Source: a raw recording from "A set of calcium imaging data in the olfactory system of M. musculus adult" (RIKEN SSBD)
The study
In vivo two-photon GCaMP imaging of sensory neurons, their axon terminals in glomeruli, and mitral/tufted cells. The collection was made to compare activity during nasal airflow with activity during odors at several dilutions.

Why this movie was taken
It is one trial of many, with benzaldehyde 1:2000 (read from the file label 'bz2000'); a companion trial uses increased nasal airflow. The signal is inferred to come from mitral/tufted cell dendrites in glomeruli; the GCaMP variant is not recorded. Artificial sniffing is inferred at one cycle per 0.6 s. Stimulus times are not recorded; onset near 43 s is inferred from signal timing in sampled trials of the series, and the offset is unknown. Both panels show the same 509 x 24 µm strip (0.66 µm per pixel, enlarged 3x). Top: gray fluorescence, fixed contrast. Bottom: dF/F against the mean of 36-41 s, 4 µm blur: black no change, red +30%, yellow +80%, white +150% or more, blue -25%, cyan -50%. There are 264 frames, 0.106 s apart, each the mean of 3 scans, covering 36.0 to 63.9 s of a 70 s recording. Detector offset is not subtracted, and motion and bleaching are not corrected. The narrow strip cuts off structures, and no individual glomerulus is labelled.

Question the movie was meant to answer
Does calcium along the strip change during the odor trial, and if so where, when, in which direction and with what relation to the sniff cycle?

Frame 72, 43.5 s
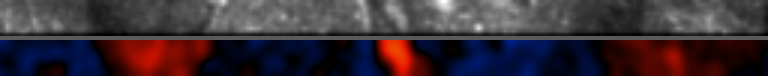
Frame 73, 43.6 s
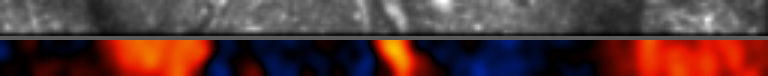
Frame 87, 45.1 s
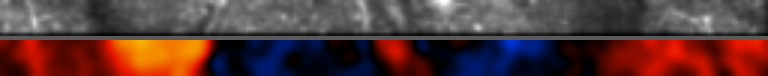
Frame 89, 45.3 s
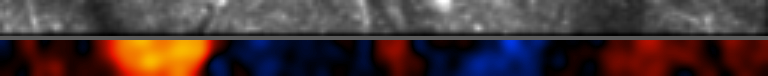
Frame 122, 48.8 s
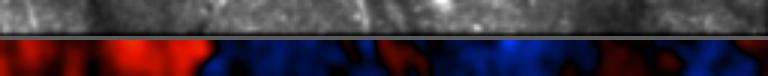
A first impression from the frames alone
Odor nearly silences the sniff-period rhythm in a patch, which then returns about twice as large. Frames show: before odor this patch swings 3-6% every 0.6 s. From about 43.5 s it sits below its mean, to about -10 to -15%, with about 1% or less of rhythm. After about 55.5 s the crests grow cycle by cycle to 14-19%. Neighbours pulse at full size during the silence, so sniffing did not stop. Established: suppression of mitral/tufted dendrites can come from less receptor input or from local inhibition. Inference: odor removes airflow drive from this glomerulus, and the return overshoots. A fall in level alone would be ordinary; loss of the rhythm followed by its doubling suggests gating of airflow-driven input. A focus change near 56 s may exaggerate the raised baseline.

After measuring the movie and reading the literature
Odor silences one glomerulus's sniff rhythm, then rebound
In one trial, while a mouse smelled benzaldehyde, one patch of the smell-processing brain area nearly stopped pulsing with each sniff although some neighbours kept pulsing, and afterwards it pulsed about 1.7 times as strongly as before; whether the odor caused the later increase is untested.

Before odor, dendrites in this patch brighten and dim by about 6% with each artificial sniff. In the companion trial the same patch beats more strongly when nasal airflow rises (6.2 to 9.6%), so it is airflow-responsive. Its beat comes about 0.17 s after that of the edge glomeruli in both movies.

When benzaldehyde arrives the patch misses its beat in the sniff in which another glomerulus lights up. For twelve seconds it sits about 13% below its earlier mean with a 1% beat, lowest at first (0.4%), later 1.8%. At odor end the beat builds over about four cycles to 10-12% with unchanged phase. Loss followed by overshoot occurs in 9 of 9 patch bins and 0 of 22 elsewhere in the odor trial, and in none in the airflow movie. The observation stands, for one glomerulus in one trial; 'twice as large' is 1.7x in the core and 1.5x relative to the local mean.

Motion or focus does not explain the silence. Registration changes nothing, and the lost level follows the airflow-amplitude map (R2 0.69) rather than blur and motion (0.21). It may explain part of the raised level afterwards, where the horizontal gradient matters as much as airflow amplitude. Frame averaging costs the beat 5%, equally throughout.

The overshoot is less secure as an effect of odor. Another glomerulus reached 2.26x its starting beat in the no-odor movie, and the middle glomerulus, also suppressed, did not overshoot. The patch itself reached only 1.15x without odor, and its rise starts exactly at odor end.

The reader read loss of rhythm as something beyond a fall in level. Between epochs the two move together (r 0.96), and sniff transients smoothed by a 0.45-0.6 s decay would give level changes close to those seen. But within epochs the relation is weak (r 0.07-0.51), and the patch's own 0.98 s decay fit overpredicts. Loss of sniff-locked excitation is thus enough; a separate gate is not demonstrated, and its cause is untested.

Suppressed glomeruli beside excited ones are known, with benzaldehyde among the odors (PMC11908152), and suppression has been tied to reduced glutamate drive (PMC8059884). What remains as possibly new is the lasting, phase-preserving overshoot. The probable source paper could not be read and may already plot it. Repeats, blanks and receptor-axon imaging would decide.

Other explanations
1. Spontaneous gain change. Silence: under 3% (abrupt at odor on and off). Overshoot: about 25%. For: in the no-odor airflow movie the 120-200 glomerulus ends at 2.26x its pre-stimulus beat, and 3 of 9 patch bins exceed 1.3x. Against: the patch core there is only 1.15x, and the overshoot begins exactly at odor end.
2. Focus or motion. Silence or beat overshoot: about 5%. Raised post-odor level: a partial contribution is likely. For: drift under 1 px (median) persists after odor; patch and bright-line sharpness fall at 43.5 s and rise near 56 s; the post-odor level map depends on the horizontal gradient (beta 0.54) as strongly as on airflow amplitude (0.58), with motion/blur alone explaining 0.21 and airflow amplitude alone 0.22. Against: registration changes no beat amplitude, drift is a slow ramp, neighbours do not gain.
3. Sniff stopped or strengthened: about 2%. Neighbours pulse at 6-25% in odor; edges do not gain after it.
4. Display, normalisation, averaging or excerpting: about 2%. Fixed F0, saturated pixels excluded, local-mean normalisation still gives 6.3 to 9.5%, averaging costs 5% equally. A 28 s excerpt cannot create the change but hides its end.
5. General rebound after suppression: not supported as a rule. The middle glomerulus is suppressed too, but its beat returns to 3.0% from 3.0% before, without overshoot; overshoot in 1 of 2 suppressed regions.

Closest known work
NEAREST OPENED: PMC11908152 (passages read). GCaMP6f in mitral/tufted glomeruli of awake mice, benzaldehyde among the odors; many glomeruli suppressed beside excited ones, interpreted with intra- and interglomerular inhibition. Same: odor-specific glomerular suppression. Differs: scored as level. LEFT AS NEW, in the passages read: per-sniff beat nearly abolished while others pulse, and its larger return with the same phase.
PMC8059884 (passages read): suppressive mitral/tufted calcium responses nearly always come with lower glutamate. Same: candidate cause. Differs: no offset overshoot found; a 2007 paper on rebound discharges in mitral cells is in its reference list (title only).
PMC7335155 (passages read): antagonism in receptor neurons; inhibitory responses seen in glomeruli. Differs: receptor neurons, mixtures.
PMC3610170 (passages read): sniff-locked mitral/tufted calcium; apparent offset responses from sniff bursts. Differs: sniffing not clamped.
PMC13116878 (passages read): airflow-driven basal activity and inhibited glomeruli. Differs: slow sensor.
PMC4219419 (opened): no match for the words sought.
PMC7378796, PMC5179112: not opened.

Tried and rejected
Rejected: duplicate frames; drift as cause of the beat changes; defocus as cause of the silence; global sniff change; saturation and normalisation; phase change before vs after, none found. Not rejected: motion as part of the raised post-odor level, and spontaneous gain drift as part of the overshoot. Discarded: the 55.5-57 s fit in a check (window too short); sharpness as a sole focus index (confounded by calcium). My earlier statement that level and rhythm are one variable is narrowed, because within-epoch correlations are weak.

